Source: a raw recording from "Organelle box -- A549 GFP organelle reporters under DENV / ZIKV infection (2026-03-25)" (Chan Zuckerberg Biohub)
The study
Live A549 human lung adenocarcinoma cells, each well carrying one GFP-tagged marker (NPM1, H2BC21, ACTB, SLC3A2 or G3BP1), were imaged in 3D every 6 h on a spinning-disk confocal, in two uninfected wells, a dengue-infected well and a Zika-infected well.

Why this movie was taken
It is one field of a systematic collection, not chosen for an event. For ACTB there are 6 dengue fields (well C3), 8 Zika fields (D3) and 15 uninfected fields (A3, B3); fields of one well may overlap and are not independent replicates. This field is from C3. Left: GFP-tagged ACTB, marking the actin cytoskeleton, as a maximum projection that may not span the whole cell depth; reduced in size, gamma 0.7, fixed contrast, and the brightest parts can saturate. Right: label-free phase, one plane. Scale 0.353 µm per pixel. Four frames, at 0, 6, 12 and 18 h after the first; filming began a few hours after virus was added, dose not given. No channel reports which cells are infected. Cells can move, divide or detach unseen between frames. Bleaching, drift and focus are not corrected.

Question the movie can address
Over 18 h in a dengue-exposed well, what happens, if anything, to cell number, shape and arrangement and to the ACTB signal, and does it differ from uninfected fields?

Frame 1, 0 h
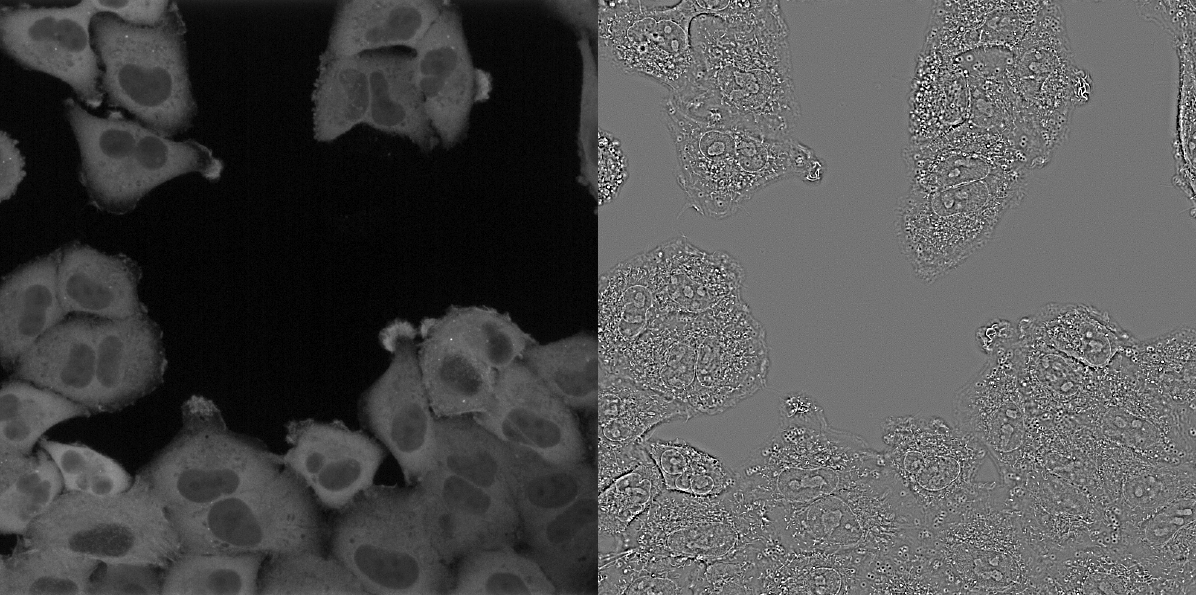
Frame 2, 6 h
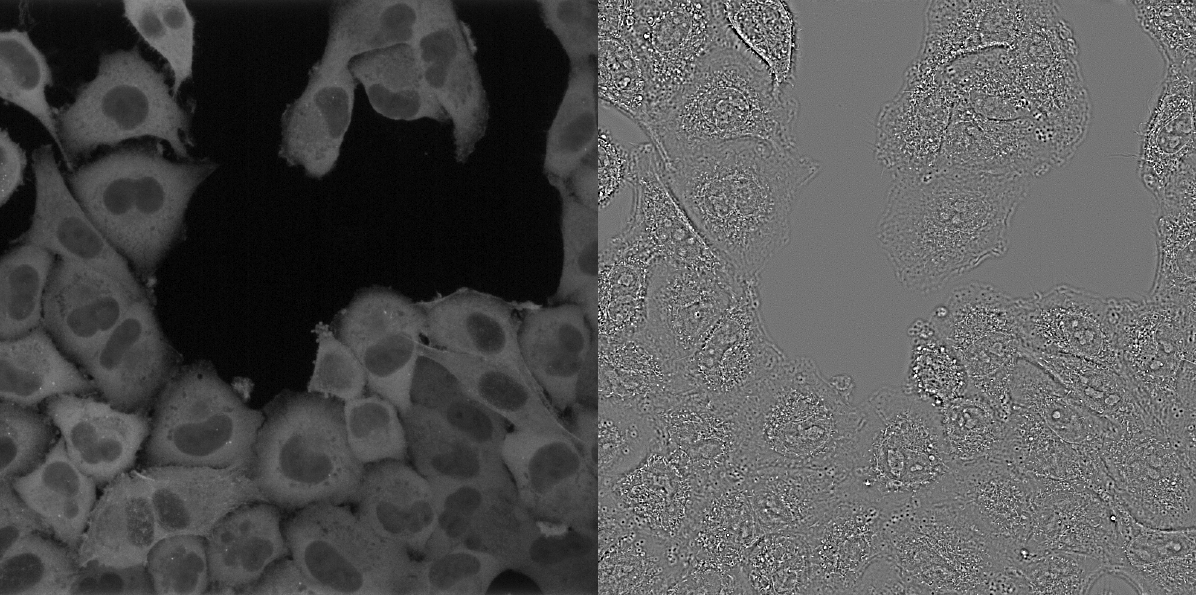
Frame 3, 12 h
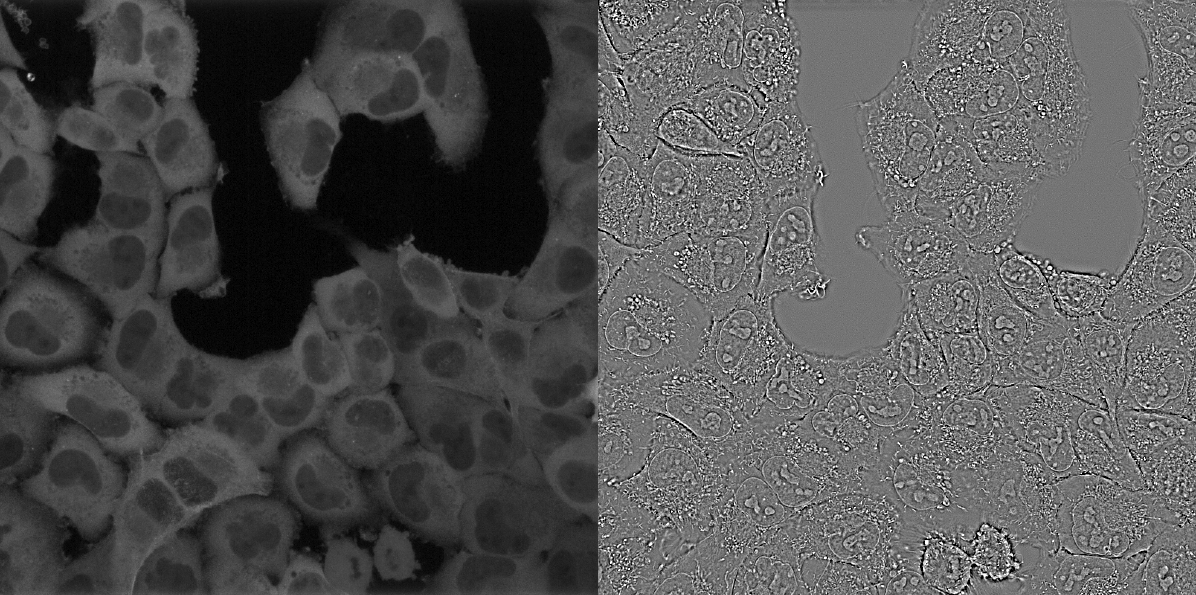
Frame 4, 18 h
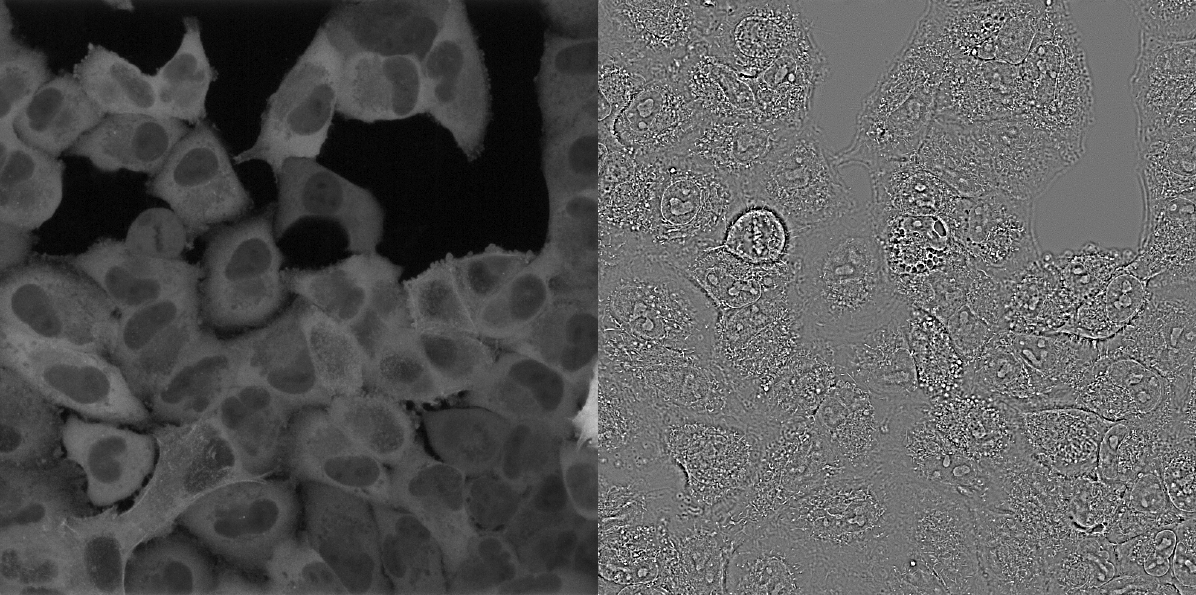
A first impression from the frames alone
An attached, ACTB-dark cell packed with phase-dark vacuoles. At 18 h phase shows one compact cell full of round vacuoles, and no such cell stood there at 12 h. Its place largely matches a hole in the ACTB signal. In other work flavivirus infection remodels ER and Zika can vacuolate cells. Here infection is unknown, and stress-swollen endosomes, macropinosomes or ER would look similar. The earlier comparison found similar cells in a second dengue field but not in four uninfected fields, all from single wells per virus condition, so this is a lead only.

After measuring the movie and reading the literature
Bubble-filled cells appear late in dengue-exposed well
By 18 hours six cells in two of three fields of a dengue-exposed well had filled with round bubbles, a form seen in neither of two uninfected fields, but too few fields were seen to blame the virus, and the first cell looks actin-dark only because, like its normal-looking neighbours, it seems not to carry the fluorescent tag.

What is missing comes first. No channel shows virus, no marker names the vacuoles' origin, and all dengue fields come from one well. Six multi-vacuolated cells in 2 of 3 dengue fields, against none in 2 uninfected fields, are too few to establish a difference.

In the main movie at 18 h one compact cell, nucleoli visible, is full of phase-dark, bright-rimmed vacuoles about 2-3 µm across, with one larger crescent vacuole. It fills a matching hole in the ACTB sheet. No vacuolated cell stood there at 12 h.

Its ACTB darkness is ordinary. It reads 9.2 against a background of 7.7, but dark, normal-looking neighbours read 8.2-8.3 at 18 h and 6.4-7.0 at 12 h. ACTB-dark cell area exists from the first frame and in uninfected fields. Non-expression of the tag is inferred. The cell may be one of the earlier dark cells; a 6 h gap forbids a firm track.

DENV_4 has five such cells at 18 h and none seen earlier. One can be followed from flat at 12 h to vacuolated at 18 h. These cells carry ACTB. In 3 of 5 the signal is lower at the vacuoles than at jittered positions (0.77-0.81, p = 0.002-0.004); in 2 of 5 it is not. Holes at scattered dark spots also occur in uninfected cells (median 0.64 in one frame), so exclusion supports real structures in three cells but is not specific to dengue.

DENV_5 has no clear case. No uninfected frame of 8 shows the form. In 54 shuffled 18 h tiles I scored five positive, all from DENV_4 and the main movie, and none of 18 uninfected; I already knew the striking cells. The Zika field shows larger lacunar spaces. Automatic counts jump from 8 to 66 in DENV_4 but do not reliably separate the main cell (6 against up to 5 uninfected; 8 against 7 relaxed, and 9-11 in Zika).

Could processing create it? Maximum projection can hide or blur ACTB holes, perhaps explaining the two failures. The single reconstructed phase plane can invert small granules and can miss vacuoles out of plane, so absences are soft; it is unlikely to build packed large discs in one cell beside normal ones. Fixed contrast and gamma cannot create the vacuoles.

Link to dengue exposure: about 60%, inferred. The nearest opened papers are dengue in monocytes (PMC8121593) and Zika in myoblasts (PMC7508361). I found no report for dengue in A549 in ten title-and-abstract searches. Left as new: live onset within 6 h in this cell type. Antigen staining, organelle markers and replicate wells would decide.

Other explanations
1. Stress, macropinosome or endolysosome swelling unrelated to infection, or a well effect: about 0.35. For: A549 cells vacuolate by macropinocytosis under a drug (PMC9267113); single dengue well; DENV_5 negative. Against: none in two uninfected fields, one of which became dense by 18 h.
2. Lipid droplets or granules inverted by focus in the single phase plane: about 0.04. For: small dark dots of this kind occur in uninfected fields, and droplets would also exclude ACTB. Against: larger polygonal packed dark discs with bright rims while nucleoli in the same cell stay bright.
3. ACTB loss on infection explains the darkness: about 0.03. Against: dark normal-looking neighbours before and beside it; all five DENV_4 cells keep some ACTB signal.
4. Debris or a dead cell on the sheet: about 0.04. Against: nucleoli visible and a matching hole in the ACTB sheet.
Rivals 1 and 2 concern cause and nature, 3 the darkness, 4 the cell's state, so they do not sum to one.

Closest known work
Nearest by virus: PMC8121593 (passages opened), dengue coculture vacuolates blood monocytes at 24 h, 82.5% against 24.1% in mock; same virus, different cell, stained fixed cells, tied to TNF-alpha. Nearest by form: PMC7508361 (passages opened), Zika-infected human myoblasts with strong vacuolation and paraptosis-like death; different virus and cell, infection confirmed. PMC9555206 (passages opened): Zika, neural progenitors, 217 of 247 infected cells vacuole positive. Monel et al. 2017, PMC5470047: not in the open collection, known only through these citations. PMC9640912 (passages opened): live dengue infection with an ER reporter, signal from about 8 h and ER expansion; no vacuoles in the passages read. PMC9267113 (passages opened): drug-induced macropinosome vacuoles in A549, no virus. Left as possibly new: live, label-free onset within one 6 h interval in A549 in a dengue-exposed well.

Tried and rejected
Against the reading. (a) My first ACTB-exclusion test (0.74-0.82 in three DENV_4 cells) lacked a null and gave 0.79 in the ACTB-negative main cell, where it cannot mean exclusion. With jittered positions 3 of 5 DENV_4 cells pass, 2 fail, and the main cell gives 0.744, n = 7, p = 0.12, uninformative. (b) ACTB holes at dark spots are not special to dengue: U2_8 frame 1 has median 0.64, 7 of 9 spots below 0.85; main frame 2 0.76 and DENV_5 frame 1 0.78 also show it. The distinctive feature is many packed vacuoles per cell, not exclusion. (c) Densest-disc detector: main cell 6 strict, 8 relaxed; uninfected frames reach 5 and 7, DENV_5 frame 4 reaches 7 relaxed, ZIKV_4 3-7 strict and 9-11 relaxed. It separates DENV_4 frame 4 (10, 13) but not reliably the main cell. Strict whole-frame counts: DENV_4 11, 7, 8, 66; uninfected 1-10. (d) DBSCAN missed the main cell, so its zeros are not evidence of absence. (e) LoG dark-blob density is led also by mitoses, blebs and bright granules. (f) Sharpness is lower in uninfected fields (59-80) than in dengue and Zika (68-104), a check, so counts partly follow focus and density. (g) Field overlap was not found between DENV_4, DENV_5 and the main movie (best correlations 0.39-0.50, only at edge strips), but this does not make them independent. The rounded dark cell at the left edge of DENV_5 frame 4 was not counted.

